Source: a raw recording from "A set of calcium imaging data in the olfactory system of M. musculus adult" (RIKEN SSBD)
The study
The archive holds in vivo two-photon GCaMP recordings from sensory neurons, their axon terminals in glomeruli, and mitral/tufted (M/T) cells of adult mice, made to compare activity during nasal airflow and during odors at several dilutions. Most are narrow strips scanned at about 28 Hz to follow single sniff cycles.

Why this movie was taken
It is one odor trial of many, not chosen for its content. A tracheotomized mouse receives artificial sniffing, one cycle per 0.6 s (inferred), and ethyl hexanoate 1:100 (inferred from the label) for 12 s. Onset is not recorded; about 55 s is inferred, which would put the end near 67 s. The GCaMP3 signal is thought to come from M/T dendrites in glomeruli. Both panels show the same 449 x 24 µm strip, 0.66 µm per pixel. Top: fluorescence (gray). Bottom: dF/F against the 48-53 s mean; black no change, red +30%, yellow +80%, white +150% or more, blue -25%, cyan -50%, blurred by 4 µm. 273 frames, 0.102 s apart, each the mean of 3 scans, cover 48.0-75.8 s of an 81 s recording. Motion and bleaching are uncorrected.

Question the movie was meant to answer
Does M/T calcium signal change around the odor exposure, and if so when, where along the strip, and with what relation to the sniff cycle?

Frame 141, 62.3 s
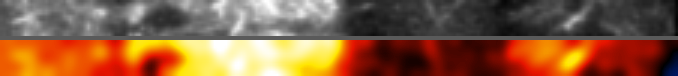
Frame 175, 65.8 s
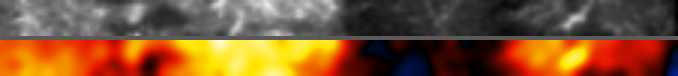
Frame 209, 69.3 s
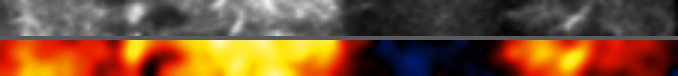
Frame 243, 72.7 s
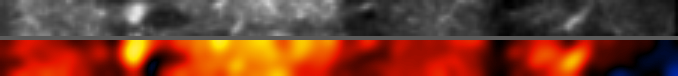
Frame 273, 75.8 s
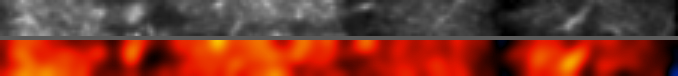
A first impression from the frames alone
One tuft group adapts fully during odor, sits at or below baseline, then rebounds above its pre-odor level about 5 s after offset. Seen: the middle tufts peak above 150%, reach baseline by about 64.7 s with odor presumably still on, are patchily below baseline at 67.0 and 69.3-70.2 s, cross baseline near 71.3 s and climb to about 25% by the end. The notes report the same rise in three other trials. A rebound argues against bleaching as the sole cause of the undershoot. Inference: delayed disinhibition as the active neighbours decline, recovery from receptor adaptation with airflow drive restored, or slowly clearing odor falling back into the sensitive range of a desensitized receptor. The last would make a high concentration silence a glomerulus that a trace then reactivates.

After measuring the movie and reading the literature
Smell unit fades, then rises after odor ends
In 4 of 4 repeats in one field of one mouse, one olfactory-bulb unit responded strongly to an odor, faded to about its starting level, then about five seconds after the odor seemingly ended rose again in time with the artificial sniffs; the cause is untested.

The tests that would settle the cause cannot be run here: there is no odor trace, blank trial, lower dilution or axon imaging, and all four movies show one field of one mouse under one odor condition.

What is seen is firm. In 4 of 4 trials one glomerulus-sized unit exceeds the display ceiling at odor onset, falls within a few percent of its starting level by about 66 s in three trials and to 7% in the fourth, then rises to +20 to +37%, half-way at 72.4-73.2 s. A sharp change in the bright neighbour at 67.2-67.4 s probably marks odor offset. The dip 'below baseline' does not hold: two trials never go negative and only one leaves its pre-odor range.

The rise is not an imaging fault as far as can be tested. It stops at the unit's borders, the adjacent gap does not follow, lateral shifts cannot produce it, and it carries a sniff-by-sniff oscillation of 0.09-0.13 dF/F. Averaging three scans still leaves almost six samples per sniff, so it cannot create this oscillation. The clipped colours hide only the first peak. The movie stops at 75.8 s, so the end of the rise is unseen. Axial drift is unmeasured and could shift levels by a few percent.

A last check changed my reading. Subtracting the gap removes most of the pre-odor oscillation (0.006-0.015 left), so that oscillation is largely shared, perhaps motion, and its phase is a weak reference. The amplitude contrast becomes stronger: about 8-22 times. But the unit still oscillates at the trough (0.036-0.057), so it is not shown to be silent. The rebound's sniff phase is closer to the odor phase than to the pre-odor phase against all three reference regions in 4 of 4, but the match is inexact, by 21-31, 43-58 and 65-112 degrees depending on the reference.

Three neighbouring regions remain 26-50% above baseline 7-8 s after offset, a fourth only 13-16%. I infer that lingering odor drives the unit again as concentration falls or adaptation lifts, at about 0.5. Release from inhibition by the fading bright neighbour is the main rival.

The kind of event is known: adapting glomerular input at higher concentration, receptor neurons silenced by saturating odor, and on-and-off output glomeruli, 28/500 measurements. What is left is one case of a late, sniff-locked return after the mean had faded. The probable source paper and Lecoq 2009 could not be read.

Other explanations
1. Delayed release from lateral inhibition: about 0.25. FOR: in 4 of 4 the bright neighbour falls (0.71-0.85 to 0.43-0.51) as the unit rises; mean at baseline with persisting sniff modulation at the trough would fit excitation held down by inhibition. AGAINST: only one neighbour falls strongly and it is still raised when the unit rises. Not excluded; inhibition can gate input without moving its phase.
2. Recovered airflow drive without odor: about 0.1. AGAINST: after gap subtraction the unit's own pre-odor sniff modulation is 0.006-0.015 against 0.098-0.131 in the rebound, so airflow drive would have to come back far stronger than before. Its phase is not a good test, since the pre-odor phase may be motion.
3. Intrinsic bulb OFF response: about 0.1. FOR: on-and-off glomeruli are reported. AGAINST: a 5-6 s lag, with no sharp transient in this unit at offset.
4. Focus drift, motion, bleaching, display: about 0.05 for the rise, but quite possible for the undershoot. AGAINST: confined to one unit, gap unchanged (-0.03 to +0.03), large sniff-locked component, 4 of 4; lateral shifts of 0-3 px change the mean by at most 0.7%. Apparent lateral drift reaches about 2.7 px; axial drift is unmeasured.

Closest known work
Nearest opened: PMC8474650 (passages), two-photon mitral/tufted glomerular output in mice: 28/500 glomerular measurements have both on and off responses, 2/500 off only, not seen in input. Same: activity after odor in a glomerulus with an on response. Left as new, within the passages read: a return 5-6 s late after the mean had faded during odor, and its sniff-locked amplitude.
PMC8369031 (opened, passages): review; receptor neurons at saturating concentration fire a few spikes and go silent, so the most sensitive glomeruli are expected to be very transient, though bulb imaging usually shows less. Same: fading. Differs: no rebound found in those passages.
PMC8059884 (opened, passages): glutamate input becomes highly adapting at higher concentration in many glomeruli. Differs: 2-4 s odor, no such rebound in those passages.
PMC3578271 (opened, passages): juxtaglomerular OFF cells and rebound firing in inhibited cells. Differs: interneurons, timed to offset.
PMC6397952 (opened, passages): mitral/tufted cells selective for falls in concentration within one sniff. Differs: timescale.
PMC4585128 (opened, passages): 30 s exposure reduces responses for minutes. Contrasts with a rise within 6 s.
PMC6666444 (Lecoq 2009, 'Peripheral adaptation codes for high odor concentration in glomeruli'): not open, title and citation only; perhaps the closest for fading.

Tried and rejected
Undershoot as a finding: rejected, 2 of 4 trials never go negative and only 1 leaves its pre-odor range. 'Silent' unit: withdrawn, sniff modulation persists at the trough. Phase against the pre-odor phase as evidence against airflow drive: downgraded, because gap subtraction removes most of the pre-odor oscillation. Exact match with odor phase: withdrawn, it depends on clock and reference region. Lateral motion, repeated frames and shared frames as the cause: rejected. Peak height cannot be measured because the display clips at +150%. A bright object near x 120-150, pulsing every few seconds, was set aside.

